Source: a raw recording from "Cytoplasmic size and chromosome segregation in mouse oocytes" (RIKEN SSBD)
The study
The authors artificially halve or double the cytoplasm of mouse oocytes, film controls alongside, and test whether cytoplasmic size affects the meiotic spindle, which has no centrosomes, and chromosome segregation.

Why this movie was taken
It is one of many recordings made to compare oocytes of different cytoplasmic size in meiosis I. Whether this oocyte is halved, doubled or a control was not recorded, nor was its stage at the first frame. Left panel: confocal fluorescence, a maximum projection of 11 planes 4 µm apart, so depth is lost. Green (EGFP) is probably spindle microtubules and magenta (mCherry) probably chromosomes; both are inferred, as the archive names no markers. Right panel: transmitted light, middle plane only. 0.119 µm per pixel, field 53 µm; 200 frames about 5.03 min apart, 0 to 1000 min; 17 frames are missing and black. Whole-field jumps are probably the microscope re-centring on the chromosomes. Images are smoothed, gamma 0.8, with fixed contrast per channel for this movie; a weak channel can show mostly background. Bleaching is uncorrected. The recording was not chosen for what it shows and may be uneventful.

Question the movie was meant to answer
How do the spindle and chromosomes behave over time in this oocyte, and, across the set, does this differ with cytoplasmic size?

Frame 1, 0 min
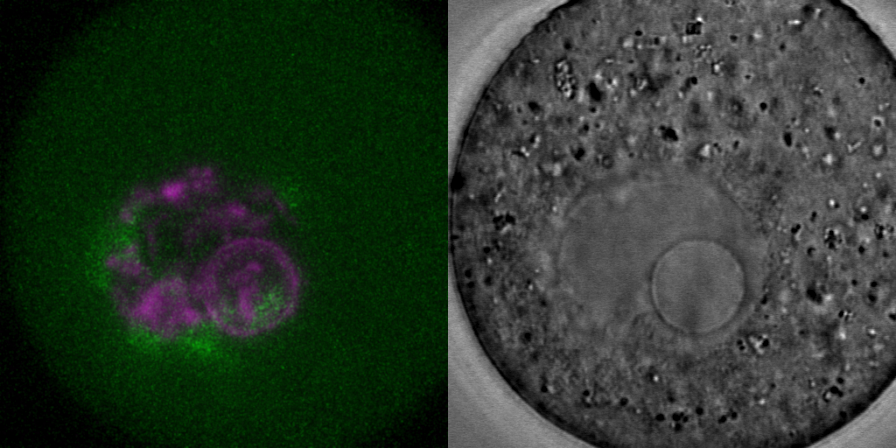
This is a mouse oocyte still at or near the germinal vesicle stage, before a spindle has formed. The large, granule-free nucleus still holds a prominent round nucleolus, and its outline, though faint and uneven in places, gives no clear sign of breakdown. The probable chromosome marker rims the nucleolus and lies in separate clumps around the nuclear periphery, so the chromatin is condensed in patches but not gathered into a mass. The probable microtubule signal is diffuse in the cytoplasm, low in parts of the nucleus and enriched beside it, especially next to the largest chromatin clump. These patches are probably microtubule-organizing centres with short microtubules; the signal over the nucleolus may come from planes above or below.

In mouse oocytes generally, Cdk1 activation dissolves the nuclear envelope. Without centrosomes, microtubules then grow around the chromosomes and are sorted into a bipolar spindle, which aligns the paired homologues, moves to the cortex and segregates one set into a polar body. The experiment asks whether cytoplasmic volume changes spindle assembly or the fidelity of segregation.

The visible cell outline suggests a diameter of about 60 µm, smaller than the usual 75–80 µm. That would fit a halved oocyte, but one cropped plane cannot settle it.

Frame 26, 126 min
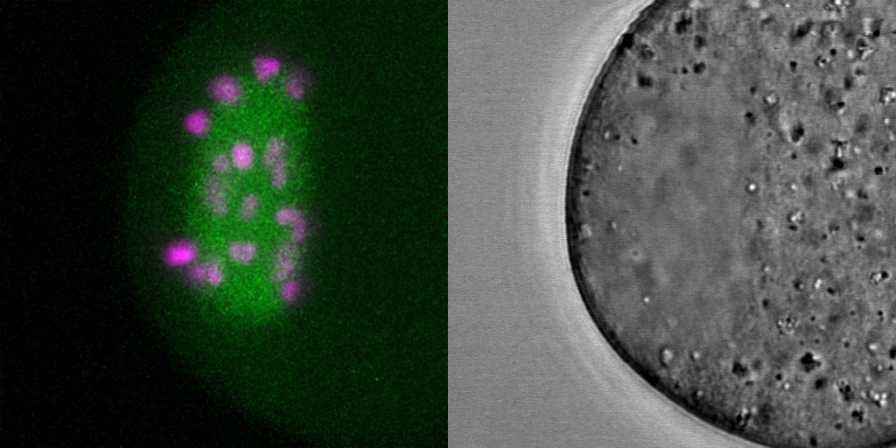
The oocyte has entered meiosis I and is turning a microtubule ball into an elongated spindle, with its chromosomes still unaligned. The nucleolus and the nuclear outline were already lost at 5 min, leaving only a fuzzy clear zone, so the envelope broke down within about 5 min, the fastest step here. By 20 min the chromatin had drawn together into dense clumps around a small central microtubule mass. The clumps then resolved into separate bodies, probably bivalents, pushed outward as the microtubules expanded through 60 min.

From about 85 min the mass lengthened parallel to the nearby cortex, from about 22 to 31 µm at a steady width of about 14 µm, with broad, unfocused ends. Kinesin-5 (KIF11) probably slides antiparallel microtubules apart, as known for the elongation of the round spindle in mouse oocytes (PMC12457643). Chromosomes remain spread along its length, some at its ends, so this is prometaphase. A few look stretched lengthwise, perhaps from early kinetochore tension or overlap in projection. The granule-free zone matching the spindle suggests it excludes organelles.

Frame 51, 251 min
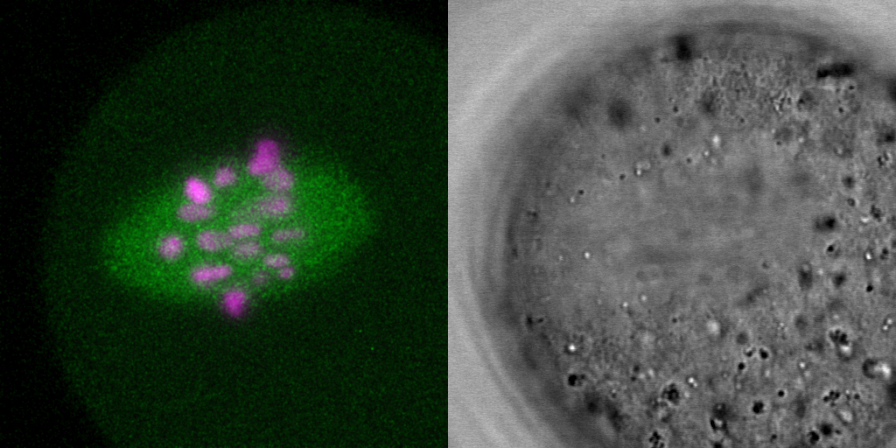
The spindle is now clearly bipolar and is drawing its bivalents toward the middle, though alignment is unfinished. Chromosomes stayed scattered along most of its length through 191 min, with two at one tip at 166 min. By 231 min they were gathering centrally, with one left near a pole, and by 251 min none remained there; all occupy a central band about 16 µm deep, so this is late prometaphase. Several bivalents lie stretched along the spindle axis, suggesting that sister pairs of homologues are being pulled toward opposite poles, probably after kinetochore motors such as CENP-E helped bring them inward.

The spindle went on lengthening to about 35 by 13 µm at 151–166 min, then appeared shorter and wider, about 29 by 16 µm from 196 min and 31 by 16 µm now, as its broad ends tapered. Dynein and NuMA probably focus the microtubules at the ends, which could shorten it, but tilt in depth could too. It also turned about 75°, mostly after 146 min. The now-blurred cell edge shows that the middle plane has left the equator, and the chromosomes now project about 10 µm from the cell centre instead of 16 µm, so the cell may have rolled and spindle migration cannot be read from this view.

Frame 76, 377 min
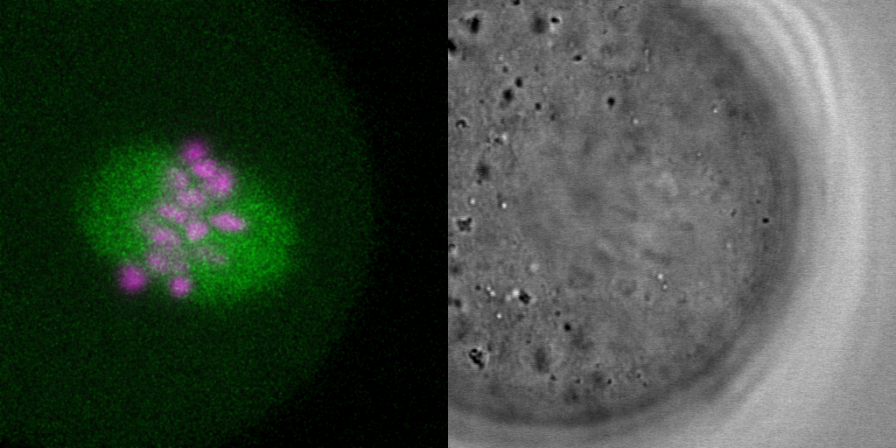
The oocyte holds its paired homologues in a rough metaphase plate on a bipolar spindle, without starting anaphase. Alignment improved fastest by 271–276 min, when the bivalents narrowed from a 16 µm to about an 11 µm band, many stretched along the spindle axis, as expected when homologues are pulled toward opposite poles. One peripheral body, probably a bivalent, strayed toward one pole, clearest at 307–322 min when it lay about 9–10 µm from the spindle centre, and was closer to the others by 332 min, so attachments were probably still being corrected, perhaps through Aurora kinases.

The spindle's visible length fell gradually from about 29 µm at 296 min to 23 µm by 342–357 min while its width held near 17 µm. It looked nearly round at 357–367 min, with chromosomes apparently scattered, and by 377 min regained a clear axis and band but only 25 µm of length. Tilt in depth probably explains the scattered view, although a truly shorter spindle cannot be excluded. The chromosomes' projected distance from the cell centre dropped to about 4 µm near 300–347 min and rose again to 10 µm. With the changing cell edge and granules, this favours the oocyte rolling over a directed migration of the spindle. No homologues have separated, so APC/C has probably not yet triggered cohesin cleavage.

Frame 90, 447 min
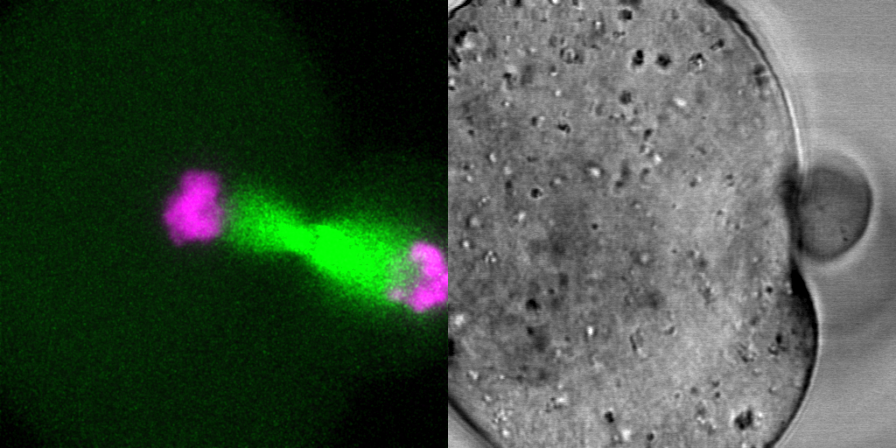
The oocyte has triggered anaphase I, separated its homologues into two sets and begun pinching one into the first polar body. Through 422 min the bivalents remained in a loose band about 12 µm deep. By 427 min two sets of half-bivalents already lay about 12 µm apart inside a still-round cell, and by 432 min they were about 25 µm apart, a rate of roughly 2.5 µm per minute. Homologues therefore parted within one 5 min step, as expected when APC/C destroys securin and cyclin B and separase cuts arm cohesin.

Between 427 and 432 min the cortex over one set rose into a granule-poor protrusion, with the spindle perpendicular to it. The sets reached about 29 µm at 437 min and then held near 29–31 µm. A dark line across the microtubules at 437 min probably marks dense antiparallel overlap that the label cannot penetrate. By 447 min the midzone had narrowed and brightened, so an actomyosin ring is probably squeezing it. A small rounded outgrowth beside the neck at 442–447 min is probably a bleb of the contracting cortex. The chromatin also brightened as each set shrank, probably by compacting.

A few bodies trail slightly behind the outer set, but none is visible at the midzone. The projection cannot confirm correct chromosome numbers. The loose band before anaphase suggests a permissive checkpoint, known in mouse oocytes.

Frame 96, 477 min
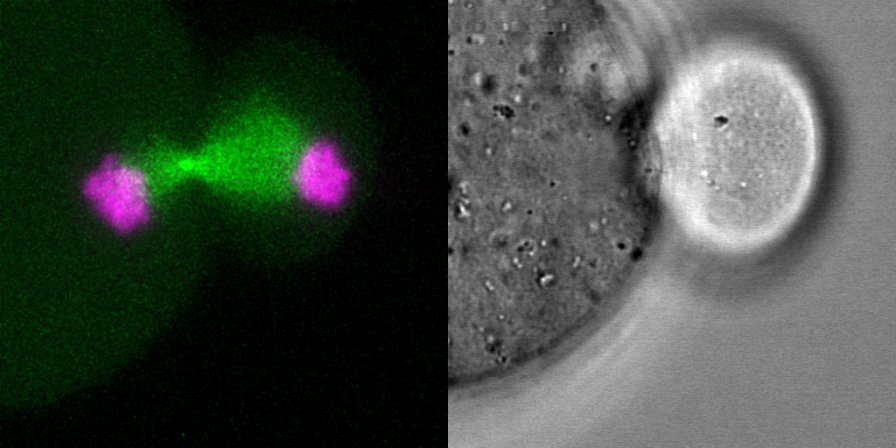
The oocyte has nearly finished expelling its first polar body, and one compact chromosome set lies on each side of a narrow neck. The actomyosin ring probably closed fastest by 452 min, when the oocyte and polar body were already rounded and joined only at a thin waist. The two sets reached about 33 µm apart by 457 min, showing some late spindle elongation. A dark gap across the bright waist at 452–462 min fits a midbody whose dense antiparallel overlap excludes the label, so abscission need not be complete.

The spindle is now coming apart: its microtubule signal dims and the sets draw back to about 25 µm, mainly as the oocyte's set nears the midbody. Tilt in depth could contribute. The trailing bodies have joined the outer set, and no chromatin lags at the midbody.

Both sets stay condensed without visible nuclei, as expected when cyclin B–Cdk1 recovers before meiosis II. The polar body, roughly 20–25 µm across, is large for this oocyte, fitting a small cytoplasm without proving it.

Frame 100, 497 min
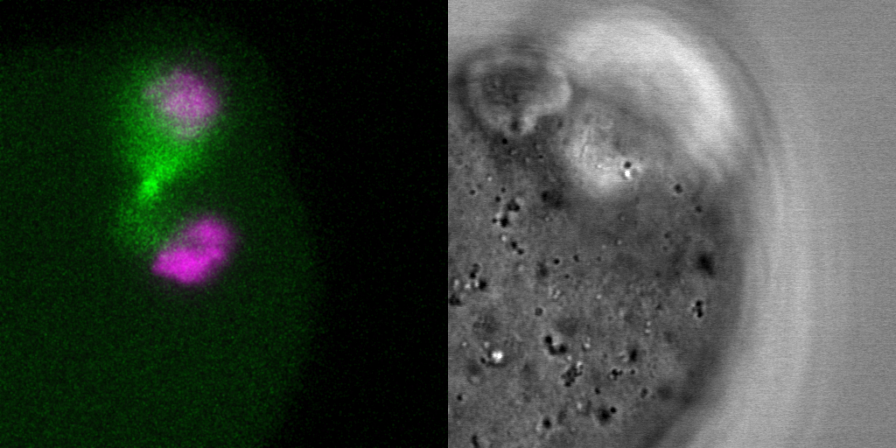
The oocyte is between its two meiotic divisions, taking apart the rest of its anaphase spindle while its retained chromosomes come away from the old spindle axis. The oocyte's set came closest to the midbody, about 8 µm, around 487 min, then swung sideways, sharpening the bend between the two halves from about 150° to 125° in projection. Microtubules now lie mostly to one side of this set and none surround it, so no meiosis II spindle is visible. Cortical or cytoplasmic actin flows, or loss of anchoring microtubules, may be moving it.

The whole assembly also turned by 70° or more as the polar body slipped out of the middle plane and its chromatin dimmed. This fits the oocyte rolling, so the shortening between sets, from 25 to about 18 µm, is probably partly tilt.

A bright microtubule waist persists, suggesting the midbody is still uncut. Both sets remain compact, with no sign of nuclei re-forming.

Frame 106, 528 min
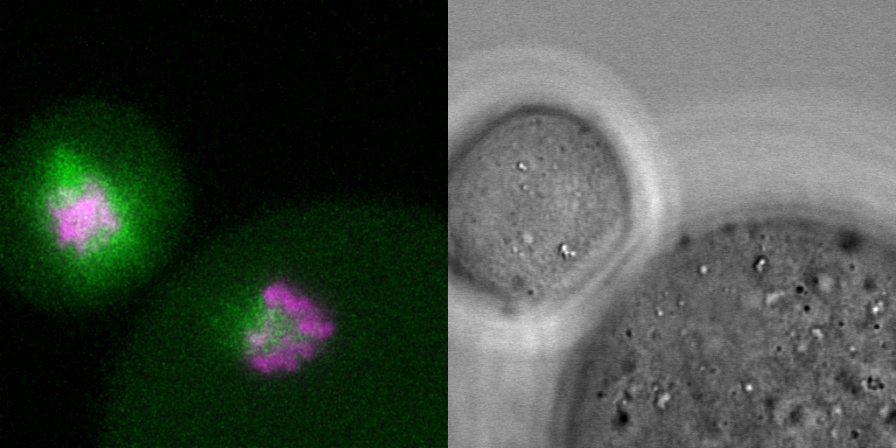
The oocyte has dismantled the last of its anaphase midzone and appears to be starting meiosis II spindle assembly. The bright microtubule waist held until 503 min, dimmed sharply by 508 min, thinned to a faint thread by 518 min and was gone by 528 min. This fits abscission, but microtubule loss alone cannot show that the membrane bridge is cut.

The oocyte's compact set loosened from about 513 min into a lobed clump. By 528 min its chromosomes partly encircle weak microtubule signal that earlier lay mostly beside them. Rising cyclin B–Cdk1 and chromatin-driven Ran-GTP probably promote this growth, although overlap in depth could contribute; no bipolar axis is visible. Microtubules in the polar body also gathered densely around its spread chromosomes, suggesting a spindle-like array there too.

The sets reached about 32 µm apart as the polar body came into focus, supporting tilt as a major cause of the earlier shortening. Neither set shows a re-formed nucleus.

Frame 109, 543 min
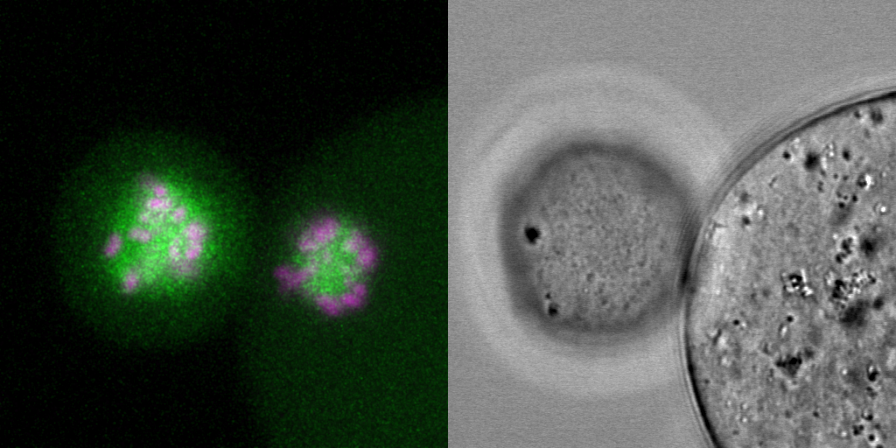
The oocyte is assembling its meiosis II spindle from inside its chromosome set, and the polar body is building a similar array. The oocyte's lobed clump opened by 538 min into a ring about 12 µm across, with its chromosomes, probably dyads, around a small microtubule ball. Microtubules no longer lie to one side, supporting growth near chromatin. Expanding microtubules and chromokinesins probably push the chromosomes outward, much as in early meiosis I. No poles are visible, although a bipolar spindle seen end-on could also look like a ring.

The polar body changed more: its chromosomes, still mostly clumped at 528 min, were dispersing by 533 min and lie as separate bodies through a dense microtubule mass at 543 min. Its cytoplasm has therefore stayed in an M-phase-like state, probably with active Cdk1. The pair is still rolling, with the oocyte edge coming into focus as the polar body blurs, so changing views may exaggerate the scattering.

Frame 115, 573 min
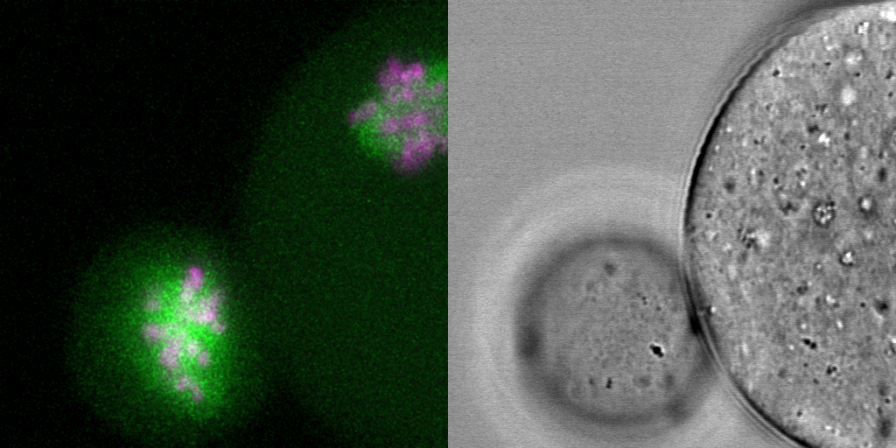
The oocyte is still enlarging its young meiosis II spindle, which shows no clear poles or metaphase plate. Its microtubule mass grew from roughly 9 by 8 µm at 543 min to about 14 by 8 µm at 558 min, so it is mainly lengthening, perhaps the start of bipolar elongation, although the field now cuts off one side. From 553 min the chromosomes lay across the mass as well as around it, so the earlier ring was probably one view of chromosomes on the surface of a microtubule ball. Continued chromatin-driven microtubule growth probably expands the assembly before motors sort it into two poles.

The polar body keeps its own dense microtubule array, with condensed chromosomes scattered through it. The array looked long at 548 min, about 20 by 12 µm, compact at 558 min, about 13 by 12 µm, and elongated again now, about 17 by 12 µm. The constant width fits a tumbling array better than repeated remodelling.

Between 558 and 573 min the oocyte's set came to lie about 31 µm from the polar body contact, up from about 12 µm in projection. The granules shifted too, so rolling probably contributes; the set or the polar body may also have slid along the cortex.

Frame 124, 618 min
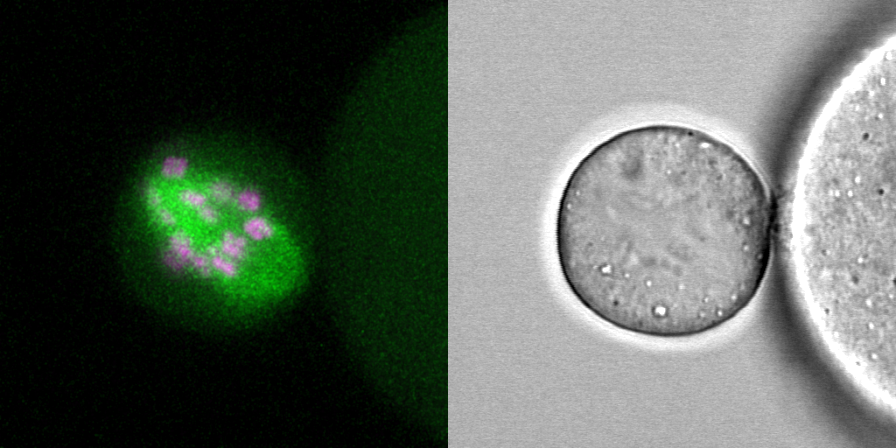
The polar body keeps its microtubules in a long, spindle-like array, although its chromosomes have not aligned. The array's visible length swung from about 20 µm at 583–598 min to 16 µm at 608 min and 22 µm now, while its width stayed near 12 µm, so most of the change is tumbling. Its longest view has grown only a little, so any true lengthening is modest. It nearly spans the polar body, now in focus at about 26 µm across, and its centre is cleared of granules.

Condensed chromosomes, some with two lobes like dyads, lie through the middle and at one tip, leaving the oocyte-facing end nearly free of them. That end pointed away from the oocyte at 583–593 min, so the array has probably turned. The polar body thus still behaves as if in M phase, with no plate or anaphase.

Through 593 min the oocyte's own assembly remained a microtubule ball studded with chromosomes, without visible poles. It has since left view, probably because tracking now follows the polar body's chromosomes, so its later progress cannot be judged.

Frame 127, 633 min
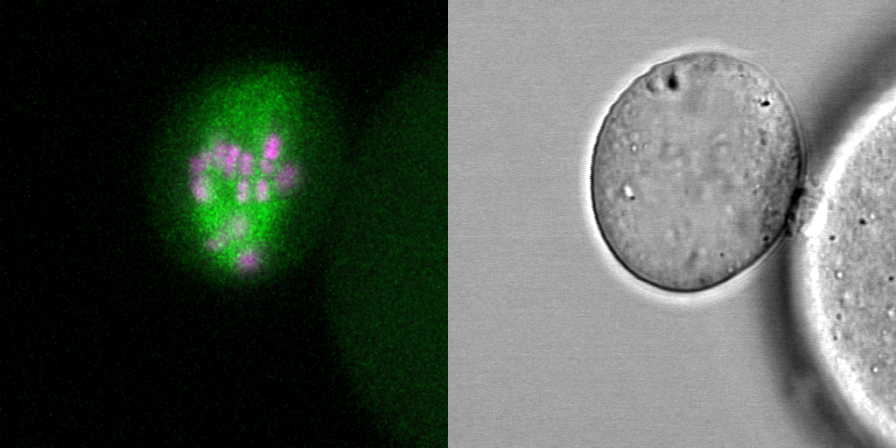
The polar body is organizing its microtubules into a recognizable bipolar spindle and drawing most of its chromosomes toward the middle, so it now resembles prometaphase of meiosis II. At 623–628 min the array looked compact, with chromosomes partly ringing it at first, probably a view nearly along its axis rather than shrinkage. By 633 min it is about 25 µm long again, roughly parallel to the oocyte contact.

Most chromosomes now occupy a band about 7 µm deep, several with two lobes stretched along the axis, as expected if sister kinetochores are being pulled toward opposite poles. Two or three still lie near one pole, leaving the other end free, so alignment is incomplete; the changing tilt could exaggerate the improvement. No sisters have separated.

The polar body's outline changed from nearly round to about 25 by 28 µm, longest roughly along the spindle. The spindle may be pressing on its cortex, although rolling could also reveal an existing elongation. The oocyte's own spindle remains out of view.

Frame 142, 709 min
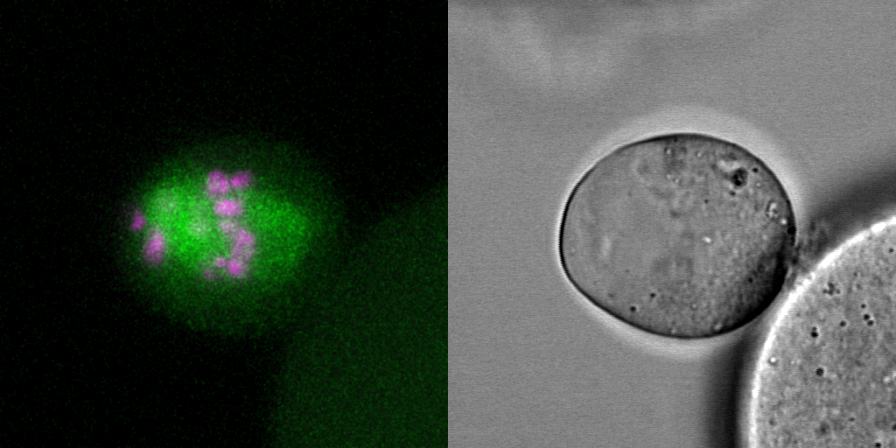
The polar body has brought most of its chromosomes into a recognizable metaphase plate, but a few remain stranded at one pole of its spindle. After a still-scattered view at 643 min, the chromosomes resolved by 658 min into a central band and a group of four or five at one pole. By 709 min the band is about 5 µm deep and 13 µm long, with two or three bodies 9–11 µm away. Some stragglers probably congressed, although overlap could hide others. The rest may have both kinetochores facing one pole, or lack the attachments needed for inward transport. The unequal groups and later plate argue against anaphase.

At 663–668 min the cortex over the stranded pole bulged, with shallow notches beside it and few granules beneath, and a slighter shoulder appeared at the opposite pole at 663 min. The spindle may be pressing on the cortex, or the nearby chromosomes may be remodelling it.

The spindle turned nearly 90°, mostly after 663 min, so its chromosome-free pole now faces the oocyte. Its visible length dipped from about 25 to 20 µm on the way, probably through tilt. The cell's long axis turned with it, supporting the spindle shaping the cell, but rolling of an already elongated polar body could look the same.

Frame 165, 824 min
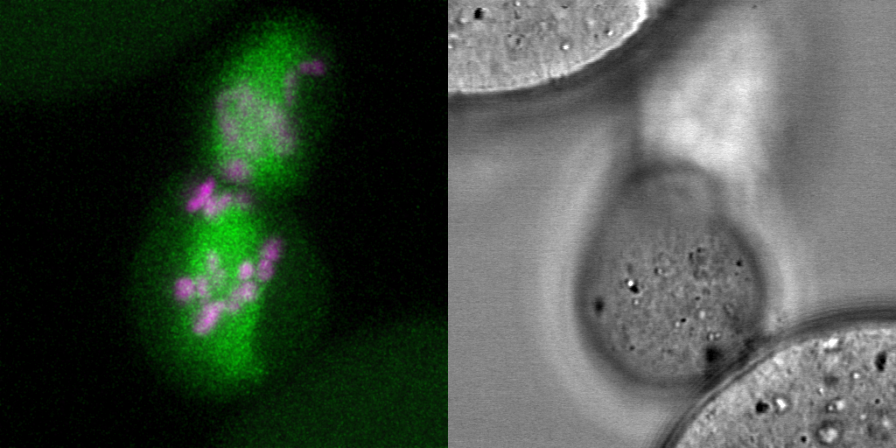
The polar body stays in a prolonged metaphase-like state. Its plate persists while the stranded chromosomes tighten against the cortex. By 764 min they form a compact group at one pole, about 11 µm from the plate, a distance that barely changes through 824 min, so sisters have probably not entered anaphase. The plate looks looser from 804 min, though tilt may contribute.

From about 739 min the cortex bulges clearly over this pole, with a notch beside it, and a bulge persists through 804 min. Chromatin-derived Ran-GTP may be building an actin cap there, as in meiosis II oocytes, although the spindle could also be pushing. No furrow divides the cell. The spindle turned about 40° by 749 min while nearby granules shifted only about 10°, and the bulge moved with its pole, supporting rotation inside the cell rather than rolling alone.

The second microtubule- and chromosome-bearing body approached from outside after 764 min and lies at another depth. It is probably another cell's polar body, not a daughter of this one.

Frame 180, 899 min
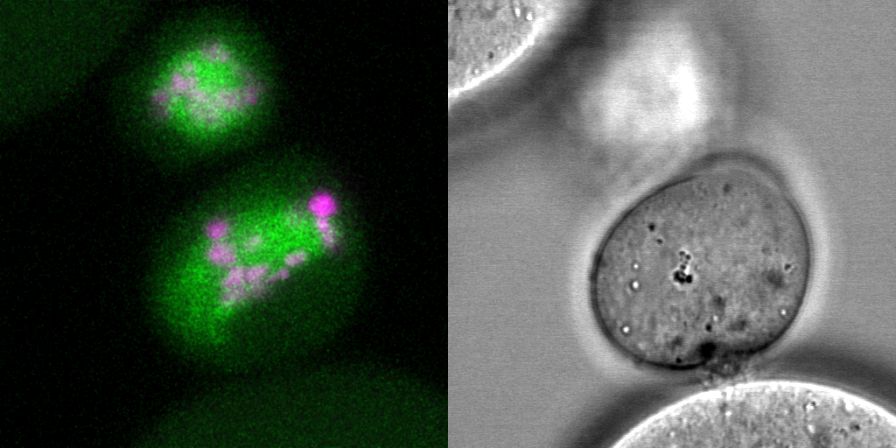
The polar body remains in its metaphase-like state, while the chromosomes stranded at one spindle pole pack more tightly. By 849–864 min they form a bright, rounded clump with one or two smaller bodies beside it, still about 12 µm from the main band at 899 min. The chromosomes may be sticking together, though overlap could exaggerate the fusion. The main band is now bent and about 8 µm deep, looser than at 709 min, but no second set has moved away. Sister separation has probably not begun, perhaps because Mos and Emi2 restrain APC/C, as in meiosis II-arrested oocytes.

The spindle turned about 50°. Its contact with the neighbouring oocyte shifted about 30° the same way, so the pair's turning explains part of this. The cortical bulge largely followed the stranded pole, consistent with local pushing or an actin cap. It looks flatter at 899 min, but the edge is also out of focus there, so a real loss cannot be claimed. No furrow forms.

The second body drew clear of this cell by 874 min, supporting its being separate rather than a daughter.

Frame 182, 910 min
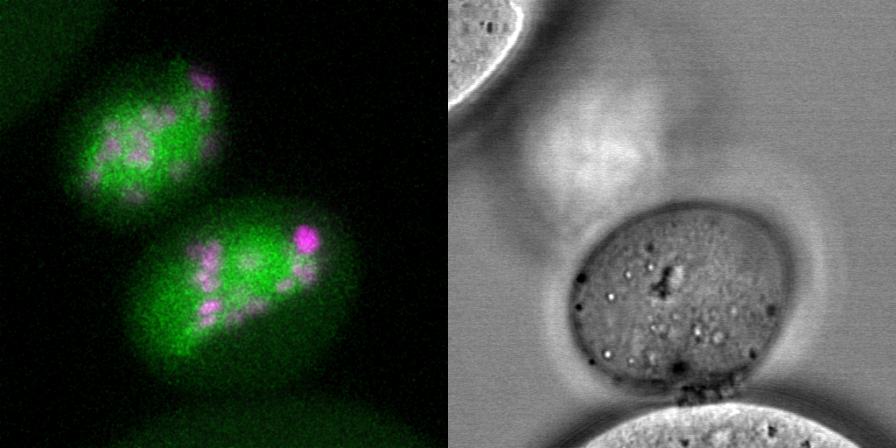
The polar body is still in its metaphase-like state. Its tight chromosome clump sits at one spindle pole, still about 12 µm from the main band, with smaller bodies between, so nothing suggests that sister chromatids have begun separating. The main group still forms a bent line of distinct chromosomes, and small shifts in it are no larger than tilt would produce.

The cortex over the stranded pole bulges clearly at 905 min, above a granule-poor zone, but looks smoothly oval at 910 min. Because the visible granules and edge sharpness change too, the middle plane is probably cutting the cell at different depths.

The neighbouring body changes most: its rounded microtubule array, about 12 µm across at 899 min, appears about 16–18 µm long by 905–910 min, with condensed chromosomes scattered through it and a few at one end. It had looked just as long around 824–834 min, so it probably tumbled from an end-on view rather than grew. It too appears M-phase-like, without a plate.

